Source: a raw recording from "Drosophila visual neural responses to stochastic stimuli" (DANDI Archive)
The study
The authors altered ion channel expression in single cell types of the motion-detection circuit in the fly optic lobe, to ask how the timing of excitatory and inhibitory inputs sets the speed tuning of motion detection. T4 cells, which detect moving light edges, receive excitation from Mi1 and Tm3 and inhibition from Mi4 and CT1.

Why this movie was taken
It is one of many recordings of Mi1 responses in control and manipulated flies, and was not chosen for what it shows. This living female Drosophila melanogaster has a dominant-negative Shaker potassium channel in Mi1 (Mi1_GC6f_ShDN). Two-photon imaging (930 nm) of Mi1 neurons with GCaMP6f, brighter when calcium rises. One greyscale fluorescence panel, enlarged 2x; scale not recorded; view may be rotated or mirrored. The clip is 195 frames over 0 to 59.69 s, about 0.31 s apart, each averaging 4 raw frames (10325-11104 of 11368), which blurs fast changes. Times assume 13 Hz; the series header says 3 Hz, taken to be an error. Visual stimuli were used in the session, but what was shown during this clip is not stored. Stored frames appear already motion-corrected, which can leave black margins and jumps; bleaching is uncorrected, contrast fixed, 1 px smoothing. Horizontal stripes or uniform flicker are probably stray stimulus light.

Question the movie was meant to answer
Does Mi1 fluorescence change over time during a visual-stimulus session in this manipulated fly, and if so where and how fast?

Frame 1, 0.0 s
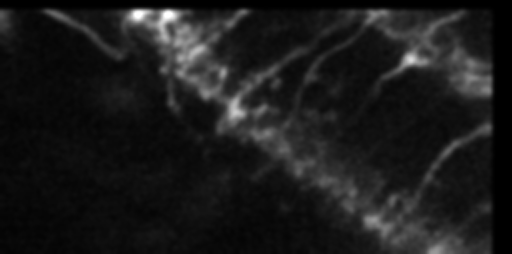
Mi1 neurons are columnar cells of the fly medulla, one per visual column, and GCaMP6f in them reports calcium along neurites that carry mainly graded voltage. In other work, photoreceptors drive L1, whose glutamate inhibits Mi1; when light brightens, L1 releases less, Mi1 depolarizes, calcium enters, and Mi1 releases acetylcholine onto T4 dendrites in layer M10. Shaker normally forms a fast-inactivating potassium channel that helps restrain and shorten depolarization. Dominant-negative subunits should disable those tetramers, so Mi1 responses might become larger or slower, shifting the excitation T4 compares with its delayed inhibition. This clip can test only whether Mi1 calcium changes, and slowly enough to survive averaging.

Mi1 arbors here form a continuous, knotted diagonal band, joined by thin, smooth neurites to a second arbor zone with a bright swelling. Mi1 branches mainly in M1, M5 and M9–10; the band is probably M9–10, with M5 beyond, since most neurites leave from one side, but a few on the other side leave this uncertain. Calcium-indicator signal is strongest at one end of the band and in scattered varicosities, weaker in the shafts. One frame cannot separate active calcium from uneven indicator expression, arbor density or focal plane, so this is a baseline for comparison.

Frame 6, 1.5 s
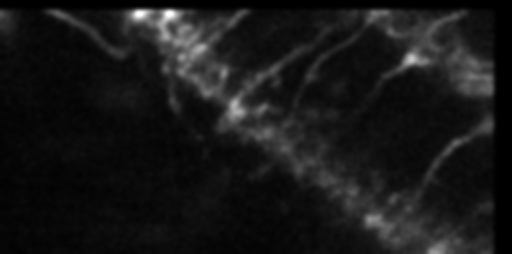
Mi1 calcium shows no response in any one column or layer over these 1.5 s. The arbor band, the node where a neurite joins it, the varicosity in the second arbor zone and the smooth neurites all dim together by about a tenth, so their relative brightness barely changes. Calcium falling equally in every arbor and shaft is possible, but so uniform a change more likely reflects slight tissue movement or excitation. A fine process beyond the band becomes easier to trace while part of a neurite on the other side fades, which fits a slight tissue or focal shift better than calcium moving along the cells.

A strong, sustained depolarization would probably have lasted several frames, so none seems to have occurred here. A faint flicker over tissue without labelled cells is probably stray light from the stimulus screen. What the screen showed is unknown, however, and brief or weak responses could be averaged away, so this stretch says nothing about whether losing Shaker function altered Mi1's response.

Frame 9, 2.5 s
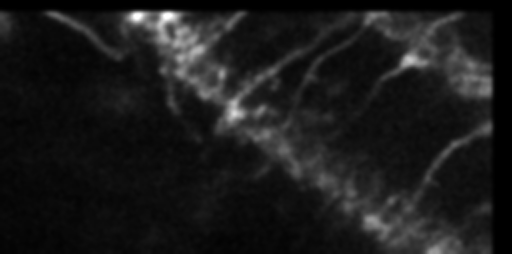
Mi1 calcium still shows no response confined to a column or layer. The node where a neurite enters the arbor band looks brighter and crisper over the last two frames, but it is not alone: from 1.5 to 2.5 s the band and a distant neurite brighten by about 15%, and the second-zone arbors by about 6%, undoing the earlier dimming. The tissue also shifts slightly, and the thin neurite running from the varicosity toward the band can be followed farther, reversing its earlier fading. Movement in focus fits this common return better than calcium entering one column, though a weak calcium rise shared by all the cells cannot be excluded.

Neighbouring columns keep their relative brightness, so no strong depolarization stood out in one of them. In other work, Mi1 responds to local brightening column by column, so a moving edge should light columns in sequence; no such sequence appears here. Mi1 may be near a resting level, or responding too briefly or weakly to survive the averaging.

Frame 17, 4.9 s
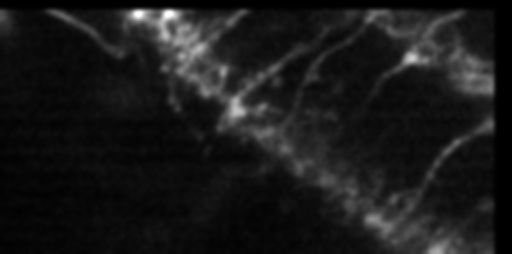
Mi1 calcium stays near its starting level through another 2.4 s, with no transient confined to a column or layer. The slight brightening at 2.5 s lasts to about 3.4 s and is gone by 4 s, but it fades in the band, node, neurites and second-zone arbors alike, which weakens the idea of a calcium rise at the entry node. Neighbouring neurites change in opposite ways: the one nearest the band's far end can now be followed into the arbors, while the fine process beyond the band breaks up and the neurite from the varicosity loses its far end. Tissue drifting or tilting slightly through the focal plane explains this better than calcium.

The cells also show no strong, slow calcium surges, so losing Shaker function has not made them visibly unstable here. Shaker channels open mainly on depolarization, so their loss would probably show little until Mi1 is strongly driven.

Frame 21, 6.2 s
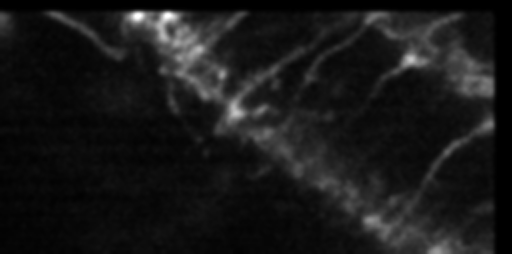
Mi1 calcium remains near its starting level, with no column brightening, no spread along the band, and the varicosity in the second arbor zone nearly unchanged. The entry node looks slightly smaller and dimmer by 6.2 s, while the short twig beside it sharpens. These opposite, gradual changes within a fraction of a column suggest tissue drifting through focus rather than a calcium signal in either process.

The fine process beyond the band makes the same point: broken up earlier, it can be followed again by 5.8–6.2 s as a faint thread with small beads, while the lower end of a neurite on the other side of the band fades. It has now appeared, broken up and reappeared, which probably reflects slow movement of the brain, though weak calcium changes cannot be excluded. Mi1 is therefore still without a visible response, so the effect of disabling Shaker remains untested here.

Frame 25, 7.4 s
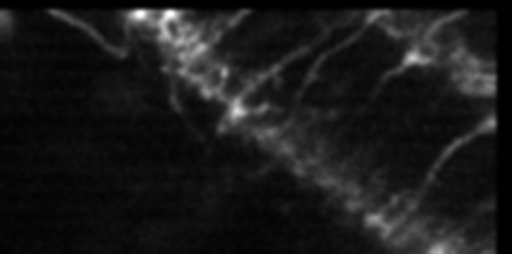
Mi1 calcium is still steady, with no response in any column through 7.4 s. The entry node regains a compact, slightly brighter core over the last two frames, reversing the shrinkage noted at 6.2 s, but a neighbouring loop of arbor sharpens with it and the whole tissue shifts slightly. The fine process beyond the band breaks up again at 6.5–6.8 s, then by 7.4 s becomes a smooth, continuous thread as its end beads nearly vanish. A calcium rise should brighten beads and shaft together, so this exchange points to a different depth of the process coming into focus.

The varicosity and the arbors around it in the second zone also hold their level, so neither arbor layer shows a response. In other work, Mi1's calcium response to light that stays bright for 5 s has a peak and a smaller sustained plateau [PMC6845231], so a lasting full-field brightening should probably have been visible; weak or brief responses could be missed. Shaker's role remains untested here.

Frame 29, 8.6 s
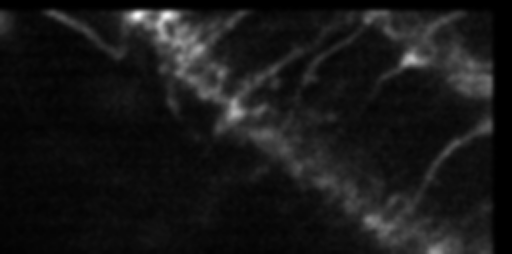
Mi1 arbors dim together between 8.0 and 8.3 s, by roughly 10–15%, in the band, the entry node and its loop, the smooth neurites and the second zone, including the varicosity. They are still dim at 8.6 s. This is the first abrupt change common to both arbor layers, and a real calcium fall is conceivable: in other work, darkening makes L1 release more glutamate, which inhibits Mi1.

Several features favour tissue movement instead. Shafts dim about as much as terminals, within one frame interval, and fine structure blurs along with the dimming. The loop loses its crisp outline, the process beyond the band breaks into a stub and faint fragments, and the neurite descending toward the band, traceable nearly to the arbors at 8.3 s, loses its lower end as the tissue shifts at 8.6 s. The flickering stray light in the background makes no matching step at this moment. A weak calcium fall shared by all the cells cannot be excluded, but no column or layer stands out from the rest.

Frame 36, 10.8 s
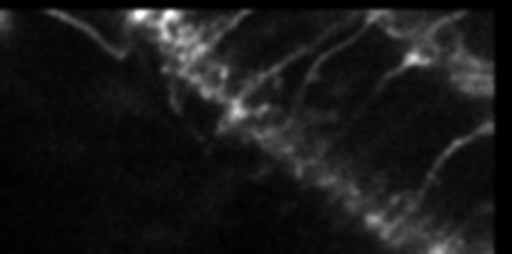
Mi1 arbors recover from the dimming at 8.6 s, again all together. From 8.6 to 10.8 s the entry node, the band, a distant neurite and the varicosity brighten by about 10–15%, and the second-zone strands by less. The recovery is uneven, with a dip near 10.2 s, and the node's side twig only fluctuates after regaining its crispness by 9.2 s. Both layers returning together could mean that a weak inhibition of Mi1 has ended, but the shafts follow equally, so a return of focus is likelier.

The bead on the neighbouring arbor loop is the best candidate for a local signal: it becomes more compact and brighter from about 9.8 s, gaining more than its surroundings. The rest of its loop gains less, however. By 10.8 s, small varicosities farther along the band also stand out more, with darker gaps between them, as expected when boutons come into sharper focus rather than fill with calcium. A small calcium rise confined to the bead cannot be excluded.

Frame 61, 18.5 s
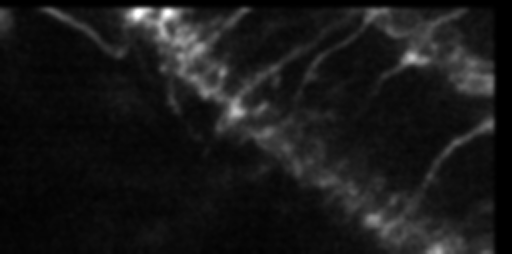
Mi1 arbors brighten and dim together by about a tenth from 10.8 to 18.5 s, without a sustained rise in any column or a sequence of activation along the arbor band. Brightness is high near 11 s, low at 13.2 s, high again at 16.0 s and low by 18.5 s. The bead on the arbor loop, the best candidate for a local signal, softens and sharpens on the same schedule, which weakens the case for calcium of its own.

The node, the middle of the band, the smooth neurites and the varicosity all take part. In other work, a light-driven response would also reach every layer of the cell, so a weak calcium change common to all columns is possible. The changes are small and equal in shafts and terminals, however, and the neurite descending from the varicosity loses its far end after shortening and lengthening earlier, so slight movement through focus, perhaps with some bleaching, is likelier.

The views are now more than a second apart, so a brief GCaMP6f transient could rise and decay between them. They argue only against strong, prolonged depolarization, so Shaker's role in shaping faster responses remains untested.

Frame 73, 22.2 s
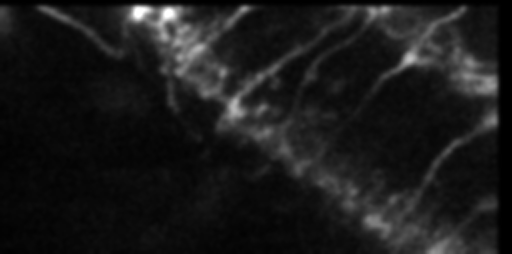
Mi1 arbors dim together to about four-fifths of their starting brightness by 19.7–20.3 s, then recover by 21.2 s while the tissue visibly shifts. The second-zone strands go further, ending about a third brighter than at 18.5 s, and more of the cells' anatomy comes into view. The neurite from the varicosity, lost partway at 18.5 s, lengthens gradually and by 22.2 s can be followed almost to the arbor band, which supports the idea that a single Mi1 cell links the two arbor layers. Another neurite emerges beside the band's far end from about 20.3 s, while the varicosity loses its side lobe and tapers smoothly into its shaft. Such changes across several columns fit brain movement bringing a new depth into focus.

The second-zone brightening is the best candidate here for calcium rising mainly in one layer, and stray light in the background flickers strongly in these seconds, so a response to the stimulus is conceivable. The strands also sharpen, however, and the band gains only about a tenth. Focus is the likelier cause, though a calcium rise strongest in that layer cannot be excluded.

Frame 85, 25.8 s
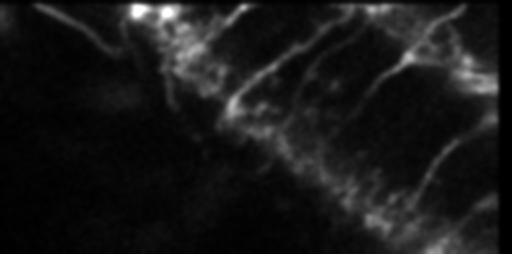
Mi1 calcium does not visibly fall when the light changes. At 24.9 s the faint glow over unlabelled tissue drops by more than half from one frame to the next, its flicker stops and it stays low. This glow is probably stray light from the stimulus screen, so the stimulus probably ended or went dark here. In other work, Mi1 hyperpolarizes to darkening and its calcium drops when L1 inhibits it [PMC6079023]. Here the arbors instead brighten by about 5% across this moment. Mi1 may already have been near its floor, or these columns may not view the screen.

The slower changes began before the light step and continue through it. The second-zone strands brighten by another quarter from 22.2 to 25.8 s, and the shaft entering the node becomes brighter and more continuous from about 23.4 s. Meanwhile the node's broad base narrows and dims, the adjacent neurite grows fainter, and the arbor loop and its bead soften. A ring of fine branches beside the varicosity becomes clearer. A depolarized Mi1 should gain calcium in its terminal as well as its shaft, so a gradual tilt or depth change is likelier, though sustained calcium in the second zone remains possible.

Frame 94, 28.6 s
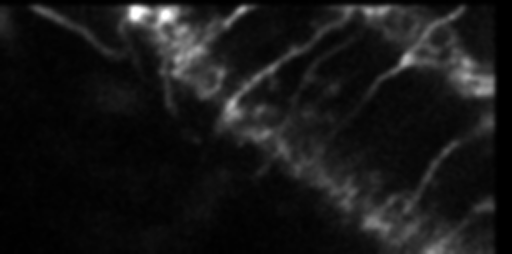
Mi1 calcium still shows no response in any column or layer through 28.6 s. The shaft entering the node, the earlier candidate for a calcium rise, stays bright and continuous for more than five seconds after it first brightened, while the node beneath it does not brighten. A GCaMP6f transient would have decayed by now, so the likelier reading is that more of this neurite lies in focus, although a sustained calcium rise remains possible.

Other neurites change in opposite ways. The one from the varicosity can be followed nearly to the arbor band at 27.7 and 28.6 s, whereas the one near the band's far end becomes fainter where it approaches the second arbor zone. The ring of arbor above the node also becomes clearer, without its surroundings brightening. Slight tissue movement through focus fits this mixture better than shared depolarization. The varicosity and second-zone arbors hold nearly steady, so those Mi1 arbors show no prolonged excitation.

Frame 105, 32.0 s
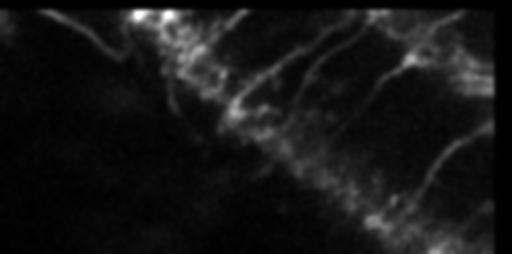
Mi1 calcium still shows no response shared by a whole cell or layer through 32.0 s, and the case for sustained calcium in the shaft entering the node weakens. That shaft gradually dims, most clearly by 32.0 s, while the node it feeds stays bright and its side twig grows crisper. The adjacent neurite, fainter since about 25 s, instead becomes stronger and more continuous from about 29.8 s. One cell losing calcium while its neighbour gains it is possible, but the trade more simply fits the earlier tilt or depth change reversing.

Other processes agree: at 32.0 s the neurite near the band's far end is bright all the way toward the second arbor zone, while the next one beyond it nearly vanishes. The second-zone arbors soften and lose about a fifth of their brightness, mostly in the last second, as the tissue shifts, and their ring of fine branches loses its outline. A calcium fall in that layer cannot be excluded, but the band shows no matching change.

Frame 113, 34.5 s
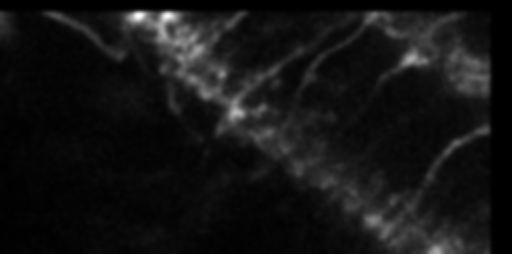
Mi1 calcium shows no rise in any column or layer through 34.5 s, but the second-zone arbors continue the dimming noted at 32.0 s. Their brightest parallel strands lose about another fifth by about 33 s, then stay near that lower level, so a calcium fall there is possible, as when L1 glutamate inhibits Mi1. The stray stimulus light shows no drop at this time, however, so nothing in the movie suggests a darkening that would drive it.

The neighbouring varicosity argues against inhibition of the whole layer: it keeps its bright core and regains the side lobe it lost around 22 s, while the branch ring beside it fades and its descending neurite loses its far end. The shaft entering the node also dims further, yet the node stays bright and the adjacent neurite remains continuous. Calcium would have to change in opposite directions within single cells to produce this, so the tissue, which also shifts sideways, has more likely moved through focus. The fall remains unproven, and Shaker's role untested.

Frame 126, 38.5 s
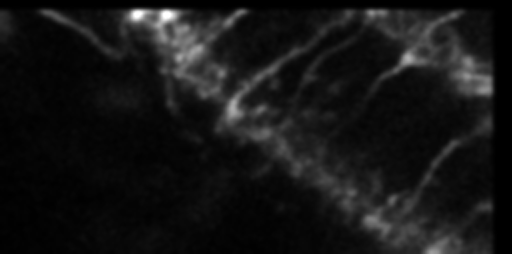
Mi1 arbors in the second zone regain the brightness they lost around 32–34 s, mostly after 37 s. By itself this could be a layer-wide calcium rise, but the cells change as a package already seen at 22–29 s. The shaft entering the node becomes bright and continuous while the node's base narrows, the adjacent neurite fades, and the arbor loop and its bead soften. The varicosity again loses its side lobe and tapers into a longer descending neurite, the branch ring beside it reappears, and an extra process returns beyond the band's far end.

Calcium would have to rise and fall in opposite directions across neighbouring columns, and redraw the same outlines, to produce this. The brain returning to an earlier depth explains it more simply, and makes the inhibition considered at 34.5 s less likely.

A second pattern runs underneath: all arbors and shafts brighten together at 35.1 s and are about a tenth dimmer at 36.0 s. The stimulus light has been off since 24.9 s, so these common swings do not need a visual stimulus, and movement probably causes them, though spontaneous calcium shared by the cells cannot be excluded.

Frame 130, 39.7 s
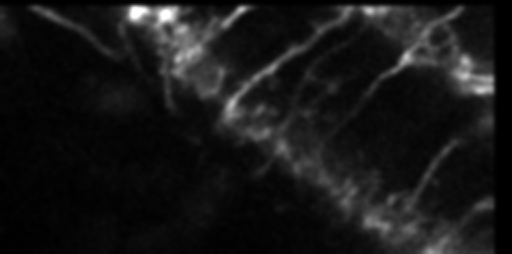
Mi1 arbors in the second zone brighten by about a third over these 1.2 s, the strongest case yet for calcium rising in that layer, but tissue moving deeper into the shift noted at 38.5 s still explains it better. The parallel strands and the bead above them gain brightness step by step, most clearly at 39.4–39.7 s, while the gap between the strands darkens and the loops of the branch ring open into sharply outlined holes. Calcium would brighten the strands without resolving their gaps.

Single neurites agree. The one from the varicosity can be followed to the arbor band by 39.4 s, as the varicosity narrows. The shaft entering the node brightens while the node's base shrinks, the adjacent neurite fades along its upper length, and the neurite near the band's far end loses its link toward the second zone. The band's middle gains about a tenth and its far end less, while the node and loop dim slightly, so depolarization spreading through whole Mi1 cells is unlikely, though a calcium rise centred on the second-zone arbors cannot be excluded.

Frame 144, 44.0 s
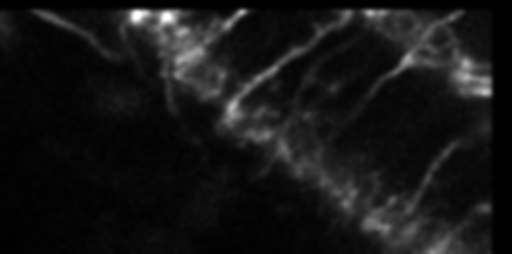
Mi1 calcium still shows no response shared by a cell or layer through 44.0 s. The shift noted at 39.7 s instead peaks around 40.6–41.8 s, when the tissue has also moved farthest sideways, and then partly reverses. At the peak the node's base dims, the adjacent neurite nearly vanishes and the varicosity's neurite reaches closest to the arbor band. By 43.4–44.0 s the node's base has recovered, the adjacent neurite can be followed again and the varicosity's neurite has lost its far end.

The second-zone strands reach nearly twice their starting brightness at 41.5 s, then lose about half of that gain by 44.0 s. A small bead between the two neurites follows the same course: it stays bright from about 40 to 42 s and fades gradually, with no quick decay. That is too slow for a single brief GCaMP6f transient, and no connected branch brightens with the bead, so both more likely pass through best focus together. The strands remain distinct at the end, so a slow calcium rise in that layer, though less likely, remains possible.

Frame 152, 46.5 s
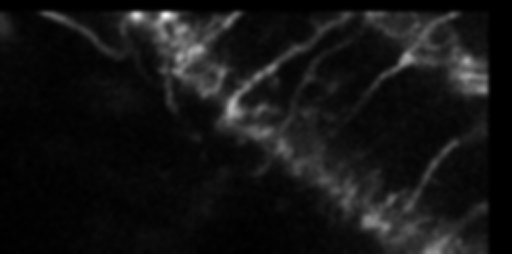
Mi1 arbors in the second zone lose some brightness over these 2.5 s, step by step from about 44.9 s, with the clearest loss in the parallel strands. A modest calcium fall, or the late decay of a rise, could do this, but the same reversal of tissue depth seen at 44.0 s is continuing. The neurite adjacent to the node's shaft, faint at 44.0 s, becomes a continuous thread reaching the arbor band by 45.5–46.5 s, while the shaft itself dims slightly. The neurite near the band's far end briefly regains a faint link toward the second zone around 45.5 s.

These cells were in much the same state around 32–34 s, when the strands also dimmed as the adjacent neurite strengthened. That recurrence makes the sustained second-zone calcium left open at 44.0 s less likely. The varicosity keeps its bright core and the band's middle shows no shared change, so no response of whole Mi1 cells is visible, though a weak fall in the strands cannot be excluded.

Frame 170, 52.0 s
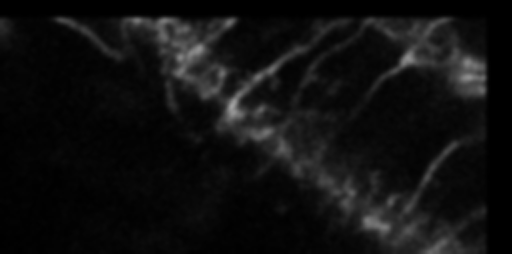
Mi1 calcium still shows no response confined to a column or layer through 52.0 s. The entry node, its side twig and the neighbouring arbor loop keep their shapes, but between 51.1 and 52.0 s the node, band, shaft and second-zone strands dim together by roughly a tenth. This repeats the common dips seen at 8.3 and 36.0 s, so it is more likely movement than inhibition of Mi1. The brightest boutons at the band's end appear to vanish from 48.3 s because the shifted tissue carries them out of view, not because their calcium drops.

The neurite adjacent to the node's shaft loses its lower end around 48.3 s, reaches the arbors again at 50.2–51.1 s, then fades there at 52.0 s while its upper length strengthens. A depth change explains this better than calcium moving along the cell. The second-zone strands go on dimming slowly from their peak at 41.5 s and end about a tenth above their starting brightness. A slow calcium decline there is possible, but the tissue has also been drifting steadily since 42 s. Brief responses could still be missed.

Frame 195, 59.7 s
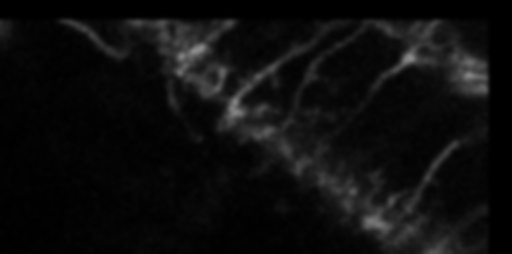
Mi1 arbors end the clip dimmer, by about a quarter on average since 46 s, yet no column or layer responds on its own. After a brief common recovery at 54.5 s, the node, its shaft, the arbor loop, the band, the varicosity and the second-zone strands all fall through 59.7 s, with a sharp common dip at 56.0 s. Calcium could fall slowly in every cell after the stimulus light stopped, but tissue without labelled Mi1 arbors dims too, and the brain keeps drifting, so a loss of collected light or focus is likelier. Bleaching may contribute but should not wait until 46 s to begin.

Single processes still change unequally, as depth changes predict. The adjacent neurite rejoins the arbor band by about 54.5–56 s and ends strong and continuous, dimming less than the shaft beside it, while the process beyond the band regains its thin thread and end bead.

Over the minute, these Mi1 cells show neither strong, prolonged excitation nor a sequence of columns activating, and no visible response when the stray stimulus light dropped at 24.9 s. Brief or weak responses could be lost in averaging and motion. Without the stimulus record or a usable control fly, the effect of disabling Shaker remains untested.

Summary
Mi1 neurons carry brightening signals through the medulla, one cell per column. In other work, brightening reduces glutamate release from L1, Mi1 depolarizes, calcium enters, and acetylcholine excites T4; GABA receptors also help create this response [PMC6845231]. Shaker channels should restrain and shorten that depolarization, and dominant-negative subunits should weaken this brake.

Here GCaMP6f reported no clear response in any column or layer and no sequence along the arbor band. Three slower patterns dominated. First, all arbors and shafts brightened and dimmed together by about a tenth every few seconds. Second, the second-zone arbors brightened around 22–31 s (nearly half above the start) and 38–44 s (nearly doubled at 41.5 s) while the shaft entering the node stood out and its neighbour faded; in between this reversed. Third, most arbors dimmed by about a quarter from 46 s to the end. The opposite changes in neighbours, and tissue shifts that accompany the second-zone changes up to 46 s, point to slow brain movement through focus. Tissue without labelled arbors dimmed in the last seconds too, which points to optics more than calcium.

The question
The movie answers partly. Fluorescence does change, over about a second to tens of seconds, most in the second-zone arbors and single neurites (compare 18.5, 25.8, 33.2, 41.5 and 59.7 s), but no change is clearly calcium. Stray light, probably from the stimulus screen, flickered until 24.6 s and dropped by more than half at 24.9 s. The common swings neither clearly followed that flicker nor stopped with it, and the arbors did not dim at the drop. By contrast, in a recording of another fly of this genotype, both arbor layers rose and fell together more than twofold over several seconds, so strong responses of that kind would have been visible here. Brief or weak responses may be lost to averaging and motion. Without the stimulus record, and with almost no arbor in view in the control recording examined, the effect of disabling Shaker is not answered.

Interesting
1. These cells stayed nearly flat, although Mi1 in another fly of the same genotype responded strongly. The columns in view may not look at the stimulus, the stimulus may have been weak for Mi1, or the cells may have adapted. Confidence is moderate for the difference and low for its cause. Mapping receptive fields with recorded stimulus timing would settle it.

2. The second-zone arbors brightened twice with much less change in the band. Calcium confined to one layer would mean that Mi1 compartments can act separately. Confidence is low, because tissue displacement changed with it. Co-expressing a calcium-insensitive red protein would separate calcium from depth.

3. The band is probably M9–10 and the second zone M5: an earlier recording of this fly shows ring-shaped arbors in the middle layer, on the same side of a thin outer band. Thin processes leaving the band's far side (7.4, 59.7 s) do not fit, because Mi1 is not known to extend far beyond M10; they could belong to another labelled cell type, or the band could be M1 with cell-body fibres. Confidence is moderate. A z-stack with a layer marker would settle it.

